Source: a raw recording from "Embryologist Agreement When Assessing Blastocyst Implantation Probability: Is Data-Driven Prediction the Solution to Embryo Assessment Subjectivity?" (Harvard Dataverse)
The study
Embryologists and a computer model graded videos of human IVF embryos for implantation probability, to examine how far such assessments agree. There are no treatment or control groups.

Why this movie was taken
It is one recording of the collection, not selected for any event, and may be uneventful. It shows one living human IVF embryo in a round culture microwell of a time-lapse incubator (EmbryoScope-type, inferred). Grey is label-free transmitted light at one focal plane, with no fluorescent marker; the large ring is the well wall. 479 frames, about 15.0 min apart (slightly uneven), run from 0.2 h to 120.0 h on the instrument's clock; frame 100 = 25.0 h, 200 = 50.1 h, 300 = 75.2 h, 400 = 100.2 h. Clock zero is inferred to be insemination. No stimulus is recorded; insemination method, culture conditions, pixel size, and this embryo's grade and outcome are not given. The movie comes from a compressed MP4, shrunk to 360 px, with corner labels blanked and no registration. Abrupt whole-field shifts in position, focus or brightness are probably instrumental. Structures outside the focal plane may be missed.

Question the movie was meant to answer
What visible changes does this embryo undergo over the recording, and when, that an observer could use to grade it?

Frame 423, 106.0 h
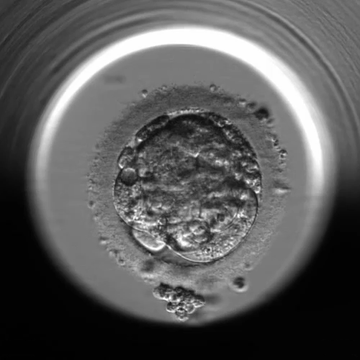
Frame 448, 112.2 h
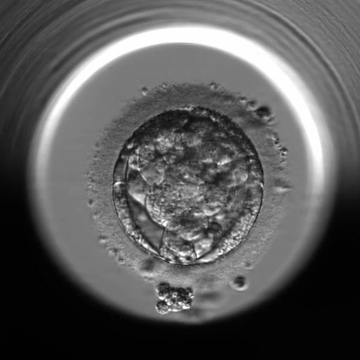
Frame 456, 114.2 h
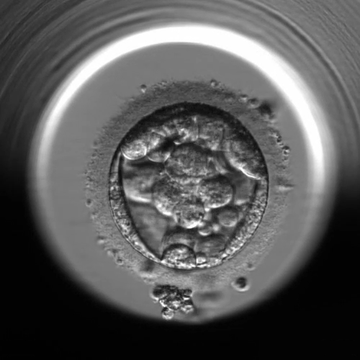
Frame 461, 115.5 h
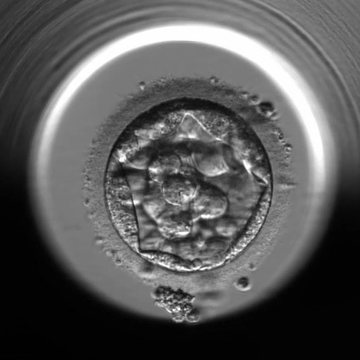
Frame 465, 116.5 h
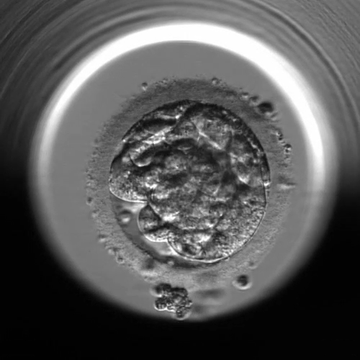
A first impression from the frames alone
Excluded bodies vanish at cavitation, and the collapse reopens part of the space without revealing most of them. Seen: at 102.7-106.2 h a clear lens, a bead row and other small bodies lie outside the morula. By 112.2 h they are no longer distinct. When the wall retracts at 116.5 h the lower lateral gap shows only a much smaller rounded body. The collapse is thus a natural test of the earlier idea that they were merely squeezed flat. Inference: the lens may have been taken up by outer cells, overgrown and incorporated, or broken down; embryonic surface epithelia in other animals can engulf debris. Displacement out of focus remains possible.

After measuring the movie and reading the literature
Fragments hidden by swelling may partly return
Small bodies outside one human embryo fade from view as it swells with fluid, and when it briefly collapses similar spots return on one rim but not clearly on another, so squeezing explains part of the loss and the fate of the largest clear body stays open.

The tests that would settle this cannot be run: there is one focal plane, no label and one collapse, and the lens cannot be followed through frames 448-464. What follows is about this one embryo.

Before the cavity forms, bodies lie between embryo and zona: a clear lens at lower left, beads on the right rim and a few bodies at upper left. The first reader saw them fade and, because the collapse seemed to expose only one small body, suggested uptake or breakdown.

The fading is real. The lens flattens from 400 px at frame 423 to 187 px at 442 with its chord nearly constant. At 440-444 it forms a clear segment between zona and cavity, and that stretch looks granular by about 448-452. Compression under a granular cell and merging into the wall would look alike here.

The second half is not confirmed. In 5 of 5 frames after the collapse the same pocket holds a clear lens-shaped body of similar chord, shifted about 16 degrees, with two smaller bodies near the zona. It may be the lens, or a new bleb. On the right rim, spot contrast fell from 6.92 to 3.59 per degree, returned to 7.03 in the collapse frames (6 of 6 above every expanded frame) and dropped to 3.81 on re-expansion.

Some measurements go against a simple return. The upper sector also rose at collapse, 1.77 to 4.87, so contraction may crowd cell granules generally. The upper-left body sector recovered only partly, and hardly at all in a narrow band (0.71 to 1.26, 2 of 6 frames). Two comparison sectors did not rise (0 of 6 each), though one partly leaves the zona. I therefore claim a reversible change for the right rim only, about 0.6 likely to be the beads, and about 0.4 that the lens survived. Engulfment is not excluded; nothing seen requires it.

Compression and shrinking of the movie could help hide thin bodies, but not by themselves time a return to the collapse.

In LIDI_1272 similar bodies fade as the cavity fills (1 of 2 movies opened); neither movie offered a collapse to test.

The record says nothing on this and the source paper was not openly available. The nearest work, a review, already states that cells, fragments or debris become clearly visible in the perivitelline space when a human blastocyst collapses (PMC8836137); in cattle, expansion hides fragments that hatching reveals (PMC7813684). Observation partly confirmed, removal not supported, phenomenon already known; the lens's fate is open.

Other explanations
1. The post-collapse clear body is a new bleb or retracted cell surface: about 0.35 for the lens. For: smooth, tracking gap, contracting cells can bleb (established knowledge). Against: matching chord and pocket.
2. The lens spread into, merged with or was taken up by trophectoderm: about 0.2; compatible with rival 1, so these do not sum. For: clear wall segment at 440-444 turning granular by 448-452. Against: a granular cell sliding over a flattened lens looks the same; no vacuole or uptake seen.
3. Returning rim spots are trophectoderm granules crowded by contraction: about 0.35. For: upper sector rises too (3 of 6). Against: two comparison sectors do not rise (0 of 6 each).
4. Engulfment or breakdown of most beads: about 0.1. For: trophectoderm can phagocytose. Against: contrast returns.
5. Loss of focus as a contributor: about 0.25; one plane only.

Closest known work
Nearest: PMC8836137 (opened, passages), a review of human embryo fragmentation. Same: the zona thins with expansion, and at collapse or contraction cells, fragments or debris become clearly visible in the perivitelline space (caption reference to Figure 3, not seen). Different: no frame-by-frame measurement in the passages read. It also cites reabsorption of fragments by blastomeres and particle uptake by human trophectoderm. Left as new: only one measured example, which is not a new phenomenon.
PMC7813684 (opened): bovine; expansion makes fragments hard to identify, mechanical hatching reveals them in over 42% of expanded blastocysts. Different species and method.
PMC10310642, PMC7539487 (opened): human cells or debris left in the zona after hatching.
PMC8085119 (opened): mouse blastocyst cells internalise 20-26% of apoptotic nuclei; about 9.5% lie extruded.
PMC9883889 (opened): excluded blastomeres stay outside the blastocyst.
PMC11092204 (opened): review of fragment internalisation at cleavage stages.
PMC13059644 (opened): collapse correlates with fragmentation. PMC6993169 (opened): no match for perivitelline, debris, fragment or extru.

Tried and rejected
Extra comparison sectors and a narrower band, run after the first draft, weakened the claim that the bodies in general return; probabilities were lowered. Tracking the lens frame by frame through 438-469 failed after about 448. A high-pass texture test did not separate the lens from granular cytoplasm because its bright edge dominates. Shift and focus checks: a check. Spots are not counts of bodies: the detector accepts any bright spot. Outlines, angles and sectors were chosen by eye.
Could processing produce it? No projection or averaging is described; the movie is one plane, compressed and shrunk to 360 px, which can hide thin flattened bodies and merge beads with granules, and this could cause part of the fading. It would not by itself create a return timed to the collapse, but focus and cell crowding might.

